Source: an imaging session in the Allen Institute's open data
# A motor cortex neuron that can turn one reward into the next

A mouse had to bring a water spout to its mouth by activating a single neuron in its motor cortex. It succeeded on exactly half of 100 trials and showed no clear improvement. Yet the successes came in runs, and the neuron's behaviour suggests one reason. After a reward, the apparatus pulled the spout away from the mouth to begin the next trial, and about a quarter of the time the neuron burst at that moment. The firing brought the spout straight back. After a miss the spout had stopped short of the mouth, this burst almost never came, and the neuron could stay nearly silent for minutes.

The neighbouring cells followed other parts of the task. The largest group of them ignored the approach of the spout, stayed quiet while the mouse drank, and fired once the licking had stopped.

## The circuit and the task

Excitatory neurons in layer 2/3 of motor cortex combine input from sensory cortex, frontal cortex and thalamus. They excite one another and the deeper neurons that send commands out of the cortex. A brain-computer interface gives one of them, the conditioned neuron, a direct and artificial effect on the world. In the published version of this task, mice typically raise that neuron's activity about twofold within 40 trials, while most neighbours change little (Daie and colleagues, 2026, bioRxiv preprint).

Here 21 hand-picked cells were imaged 125 µm deep in the primary motor cortex of a male mouse nearly four months old. The cells carried the calcium indicator GCaMP6s, which brightens when a neuron fires and fades over a second or two. Activity is given as ΔF/F, the fractional rise above resting brightness, so a value of 1 means a doubling. A few minutes of rest preceded the 24-minute task.

Each trial began with the spout withdrawing to its far position, followed 0.18 s later by a tone. Whenever the conditioned neuron's brightness exceeded a threshold, the spout stepped forward, with a delay of 0.1 to 0.2 s. If it made nine steps, about 6 mm, within 10 s, the next lick released a drop of water. The spout then stayed at the mouth until the next trial, which could not begin until the neuron was quiet. All measurements below come from this one session.

## Rewards came in runs, without clear learning

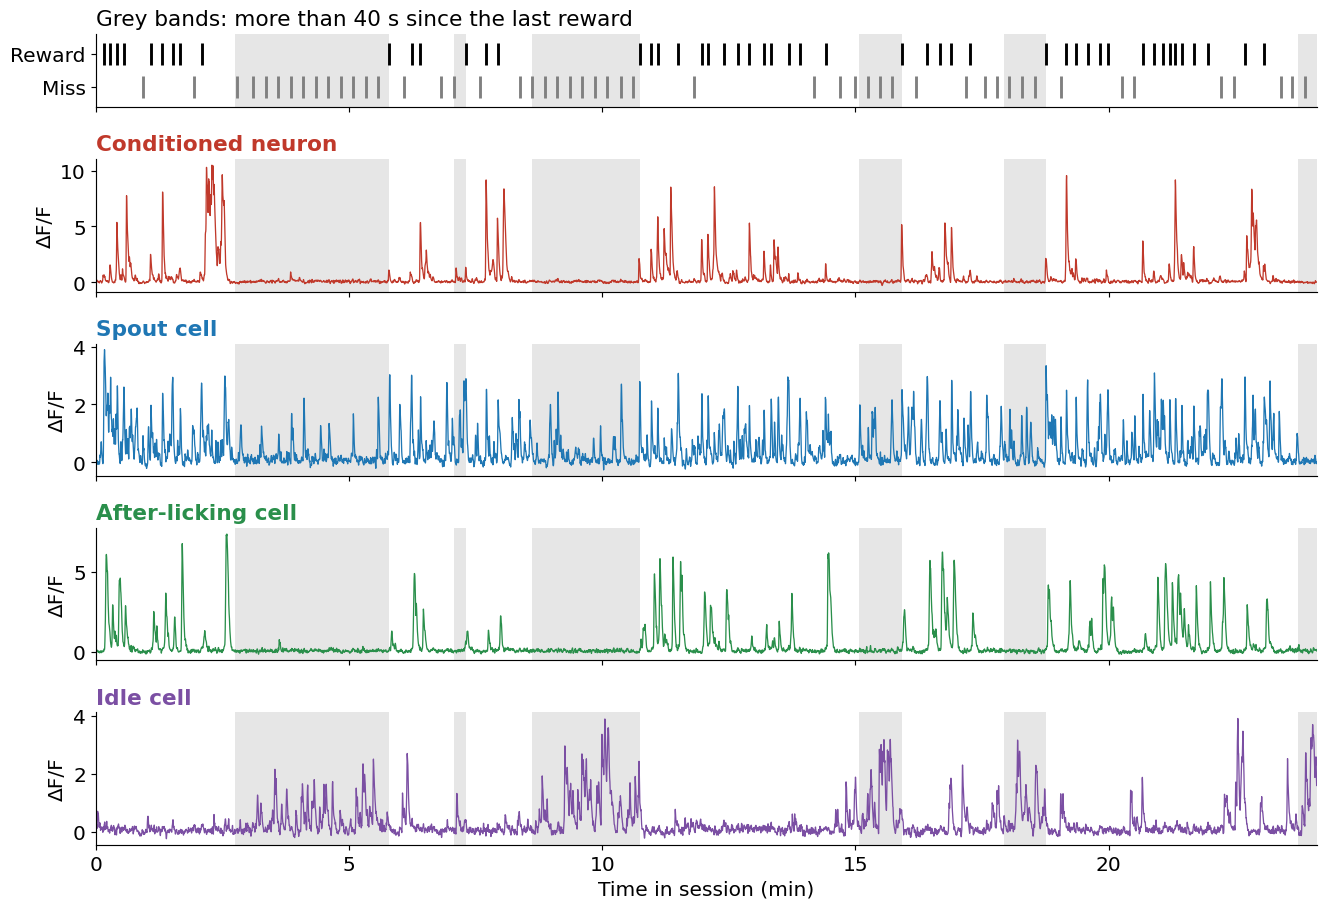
The figure shows every outcome above the activity of four cells. The conditioned neuron worked in bursts, meaning abrupt rises of at least 0.6 ΔF/F. It burst on 38 of the 50 successful trials and on only 2 of the 50 misses. The other 12 successes came with weaker or more gradual activity, and a couple may have been won by measurement noise.

A success was followed by another 66% of the time, whereas a miss was followed by a success only 33% of the time. Outcomes switched 33 times, against about 50 in shuffled orders (p < 0.001). The mouse won eight of its first ten trials and soon afterwards missed twelve in a row.

Successes rose from 21 in the first half to 29 in the second, but the threshold was lowered twice early on. Once it was fixed, the mouse won 20 of 39 trials and then 21 of 40, still in runs, although a slight dimming of the cell could have hidden a small gain. The neuron burst 38 times in the first half of the recording and 43 times in the second. Its average activity during trials edged up from 0.62 to 0.75 ΔF/F, a change well within chance. What mainly varied was whether the neuron was in an active or a silent spell.

## The conditioned neuron bursts as the spout departs

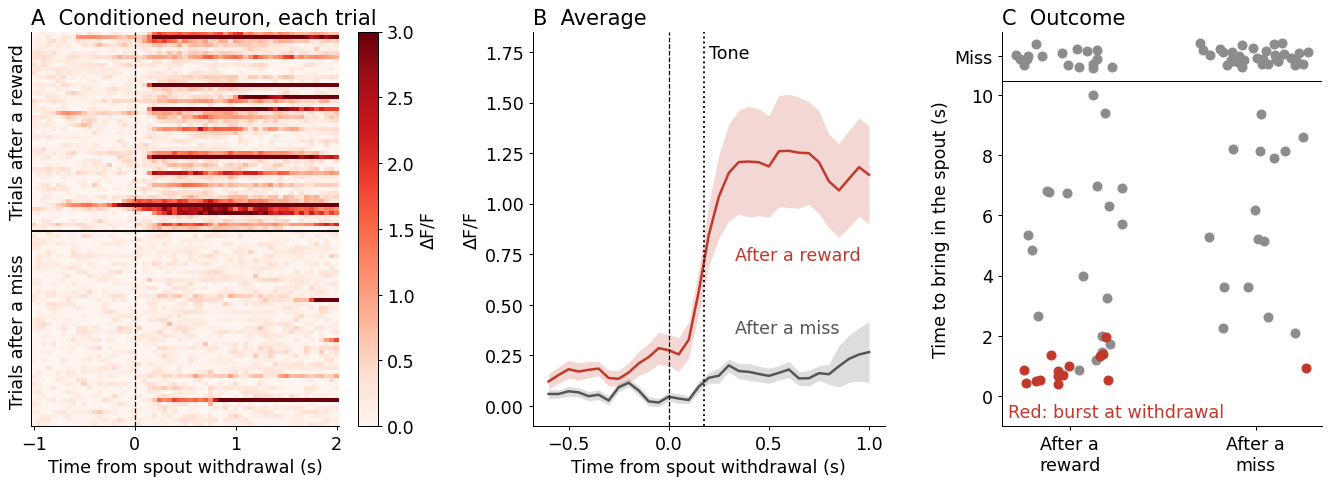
On 14 of the 50 trials that followed a reward, the neuron burst within 0.35 s of the spout starting to withdraw. On the 49 trials that followed a miss, it did so once (p < 0.001). Averaged over all trials of each kind, its activity jumped by 0.88 ΔF/F after a reward and by 0.10 after a miss.

The bursts began about 0.15 to 0.2 s into the withdrawal, almost together with the tone. That leaves the tone very little time to act, so the spout is the likelier trigger, although the two events were too close to separate firmly. The bursts were not simply late effects of drinking. They occurred anywhere from 6 to 21 s after the reward, and bursts were ten times more frequent in this brief window than at other moments 3 to 10 s after a reward. A jolt of the brain is also unlikely. On those 14 trials the neuron rose by 2.6 ΔF/F and faded slowly, as calcium does, while no other cell rose by more than about 0.2.

All 14 trials ended in success within 2 s. Of the session's 20 successes that fast, 19 followed a reward, and the other began with the lone withdrawal burst after a miss. With the withdrawal bursts set aside, the success rate after a reward falls from 66% to 53%, against 31% after a miss. The remaining gap is uncertain (p = 0.07), so these bursts account for part of the streakiness and a slower change of state may supply the rest.

The response was present on the second trial. It followed 25% of rewards in the first half and 30% in the second, so it does not appear to have been learned that day.

The probable mechanism is sensory. Stimulating whisker sensory cortex is known to excite some layer 2/3 cells of whisker motor cortex at short latency (Sreenivasan and colleagues, 2016, Neuron). A spout sliding away from the face could drive this neuron through a similar pathway, or provoke a quick movement that does. After a miss the spout withdraws from farther away and would be a weaker stimulus. The one exception came when it had crept seven of its nine steps. However, the spout left from the mouth itself only after rewards, so reward might instead make the cell more responsive. In either case, an existing response closed a loop through the apparatus, and quick successes need not have reflected any new skill.

## Nearly half of the neuron's bursts earned nothing

Of the neuron's 81 bursts, 40 fell within trials. Another 38 fell in the pause after a reward, when the spout was already at the mouth and firing could not earn water. They appeared in 15 of the pauses after a reward and in just one of the shorter pauses after a miss. The first burst in a pause typically came about 5 s after the water, well after drinking had ended.

These bursts often came in volleys, and a single long episode contributed 12 of them. Riding on leftover calcium, they reached a median peak of 5.6 ΔF/F against 2.3 within trials, but individually they were not clearly stronger. Bursts that started from a quiet cell peaked at about 2 ΔF/F in both settings.

Because each trial waited for the neuron to fall quiet, activity after rewards added 146 s of waiting, a tenth of the session. Daie and colleagues also found that activity after reward lengthened the pauses between trials.

A reasonable guess is that the neuron belongs to something the mouse does when the spout is close, such as touching it with its face or paw. Contact with the spout cannot be the whole explanation. The cell also burst during the rest period, and in mid-trial while the spout was still far away.

## Three neighbours fire as the spout arrives

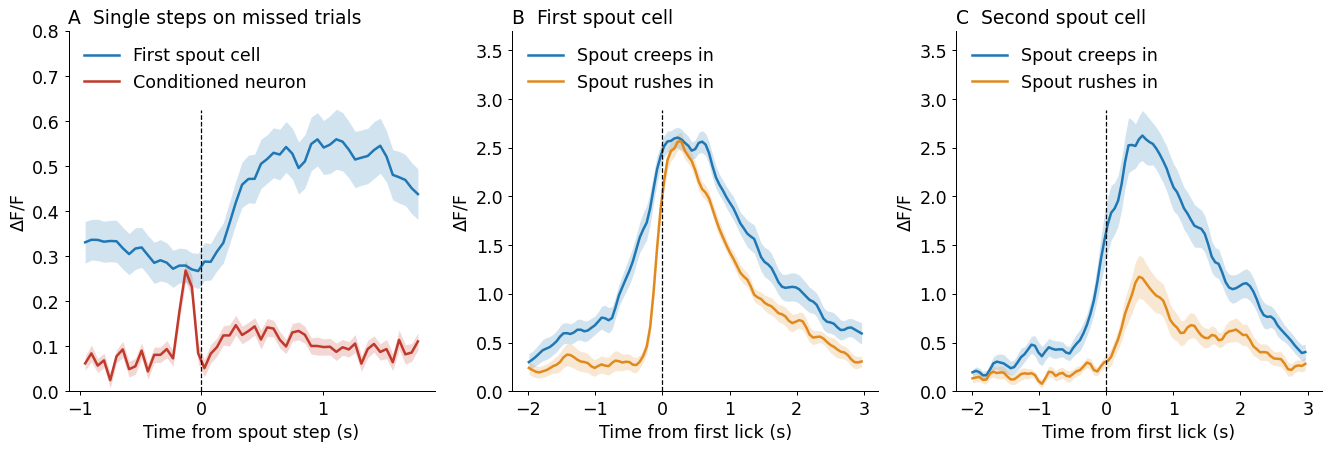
Three cells, here called spout cells, rose as the spout arrived and peaked within about 0.3 s of the reward. The first of them exceeded 1 ΔF/F on all 50 rewards.

An accident of the apparatus shows that this cell needs no reward. The threshold lay so close to the conditioned neuron's resting brightness that measurement noise crossed it about 5% of the time. Even on missed trials the spout therefore crept forward, by a median of five steps. Isolated steps were preceded by a blip lasting only about 0.15 s, far too brief for a calcium signal (panel A). Much of the feedback on missed trials thus said nothing about the neuron's firing, which may have made the task harder to learn.

Across 118 such steps, with no water and no tongue contact, the first spout cell rose by about 0.2 ΔF/F on average, responding clearly to roughly one step in five. At the same moments in other missed trials it rose by 0.03 (p < 0.001). The conditioned neuron showed no lasting response. News of a 0.7 mm step thus reaches this patch of cortex, either as sensation or through the mouse's reaction to it. A movement of the mouth is a good candidate, because all three cells also fired during three unrewarded bouts of licking at a stationary spout.

The other two spout cells depended on how the spout arrived. In half of the successes it rushed over the last 2 mm, in a median of 0.17 s, and in the other half it crept, taking 1.1 s. During the first second of licking, one cell reached 2.3 ΔF/F after slow arrivals but only 0.85 after fast ones (panel C). The other reached 0.87 and 0.36 (both p < 0.0001). The first spout cell differed little, at 2.4 and 2.2 (panel B).

On slow arrivals the tongue usually met the spout before it had arrived, in 19 of 25 trials against 4 of 25. The spout also tended to stop slightly farther out, and distance predicted the response about as well as speed. These two cells may therefore accompany stretching for a distant target. Since strong bursts made the spout rush in, the two cells were weakest when the conditioned neuron was strongest. That could be mistaken for inhibition between them, but the route through the spout is a simpler explanation.

## Seven cells fire after licking ends

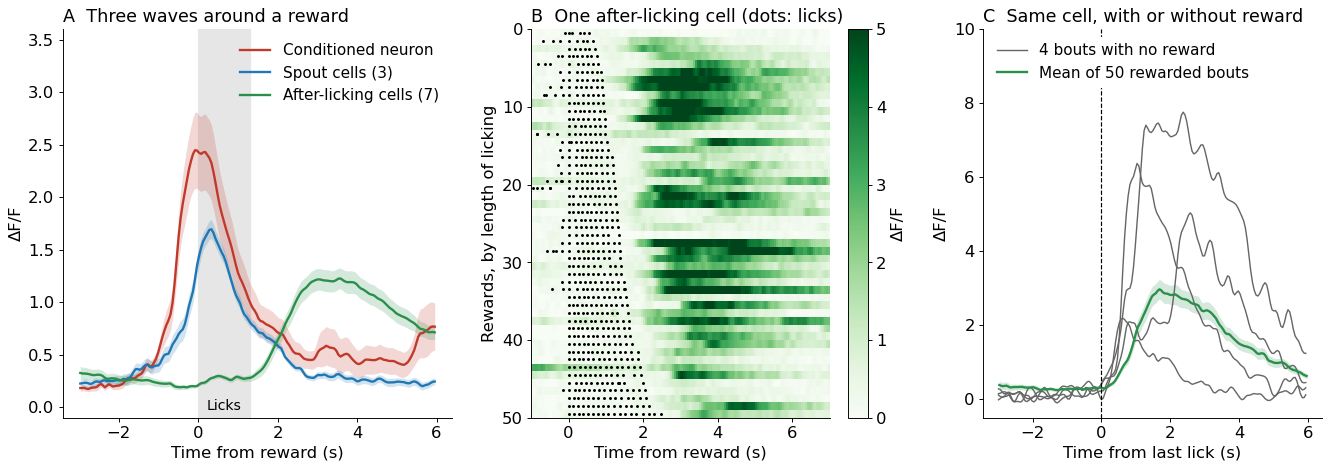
Each reward came with three waves (panel A). The conditioned neuron rose first, the spout cells followed, and the mouse licked for a median of 1.3 s. Then seven of the 21 cells came on, peaking on average between 2.5 and 4.7 s after the water. Two of them fired after most rewards, two after about half, and three after only about a quarter. The four strongest were above 1 ΔF/F for 9 to 14% of the task, but for no more than 0.4% of the rest period.

The joint rise of those four began a median of 0.5 s after the last lick, and it followed the last lick on 42 of the 44 rewards where an onset was clear. Longer licking delayed it, by about 0.6 s for each extra second (r = 0.48, p = 0.001). The coupling was loose, however. Onsets were hardly more tightly timed to the last lick than to the reward itself.

Licking without a reward helps to separate the two. The most reliable member responded after 47 of the 50 rewards, with a median peak of 3.5 ΔF/F (panel B). It also fired after all four unrewarded bouts of five or more licks, with peaks of 2.0 to 7.5 (panel C). A fifth bout of just two licks produced nothing. For this cell, the end of licking seems sufficient, although three of the four bouts fell in pauses after a reward, when water may have remained on the spout. Other members followed unrewarded bouts less reliably. The end of a missed trial left the whole group unmoved.

The group was also more active after a reward that followed a miss than after a repeated reward, at 1.32 against 0.79 ΔF/F (p = 0.008), although licking lasted equally long. This hints at sensitivity to recent history. It remains tentative, because the most reliable member did not share it, and the first and second rewards within nine runs did not reliably differ.

Daie and colleagues also saw motor cortex activity change as drinking ended, and cerebellar Purkinje cells ramp their activity before a lick bout stops (Gaffield and colleagues, 2022, eLife). The cells here mostly came on too late to be stopping the tongue. They more probably accompany whatever the mouse does next, such as swallowing, wiping its mouth or resettling its paws. That is a guess, since only tongue contacts were measured.

## One cell wakes when the rewards stop

The idle cell, at the bottom of the first figure, was active mainly when the others were not. From 3 to 20 s after a reward it exceeded 1 ΔF/F only 1% of the time. Once 40 s had passed without water, it did so 27% of the time (p < 0.001 against time-shifted activity). The rise recurred in all six long gaps without reward, with the first large event coming 24 to 66 s after the last drop, so slow drift cannot explain it. The cell was also active for 13% of the rest period. Another cell showed the opposite pattern, falling from 0.50 ΔF/F shortly after a reward to about 0.1 in the long gaps.

During runs of misses, the start of a trial briefly quietened the idle cell. Its activity dropped from 0.70 to 0.32 ΔF/F about 2 s after the tone, then recovered to 0.74 later in the trial. The circuit was still registering the start of trials while the mouse was failing them.

A plausible guess is that this cell prefers stillness or low arousal. In whisker motor cortex, about half of layer 2/3 cells reduce their firing when whisking begins (Sreenivasan and colleagues, 2016), and similar suppression could operate here. One result argues against reading it as a signal of giving up. After a miss, its activity did not predict whether the next trial would succeed.

## The population reports the past better than the future

Few cells were needed to tell whether the mouse was waiting, licking or had just finished. On held-out trials, one second of activity from the 20 neighbours identified the phase 94% of the time, where chance is 33%. The best single cell, an after-licking cell, reached 81%, and the best pair reached 89%, as did eight randomly chosen cells.

In the 2 s before a trial, the same neighbours revealed almost perfectly whether the previous trial had been rewarded. They scored 0.98 on a scale where 0.5 is chance and 1 is perfect, probably helped by lingering calcium from the after-licking wave. For the outcome of the coming trial they scored 0.52. A weak forecast could have been missed, since the previous outcome alone scores 0.67, and Daie and colleagues found that higher activity before a trial predicted a faster success.

The conditioned neuron was also largely independent of its neighbours. They predicted only 13% of its moment-to-moment variance, compared with 41 to 52% for each of the four strongest after-licking cells. Its bursts were therefore not part of a general surge, and whatever drives them lies mostly outside this small sample.

The remaining eight cells had no clear role. Five showed small rises around licking, of 0.15 to 0.31 ΔF/F, which could be light from surrounding fibres. Three were plainly active, with peaks of 2.5 to 8.9, but had no dependable response to reward.

## How far this goes

The cells were chosen by hand, so their proportions do not describe motor cortex as a whole. Measured brain movement was usually below 1 µm. It tracked up to 27% of the variance in the spout cells, probably because licking moves the brain, but only 4% in the conditioned neuron, and it had largely subsided when the after-licking cells peaked.

The task program also scheduled blue light for photostimulation between trials, and the mouse had received a virus whose identity was not recorded. Whether light was delivered is unknown, and the traces show no sign of it. It is unlikely to explain the after-licking wave, which usually began before the scheduled light and was absent in the light period after a miss. An effect on learning, or on the bursts between trials, cannot be excluded.

The main reading makes a testable prediction. If the spout were brought to the mouth and withdrawn after a miss, with no water given, the conditioned neuron should sometimes burst and the run of failures should end sooner.

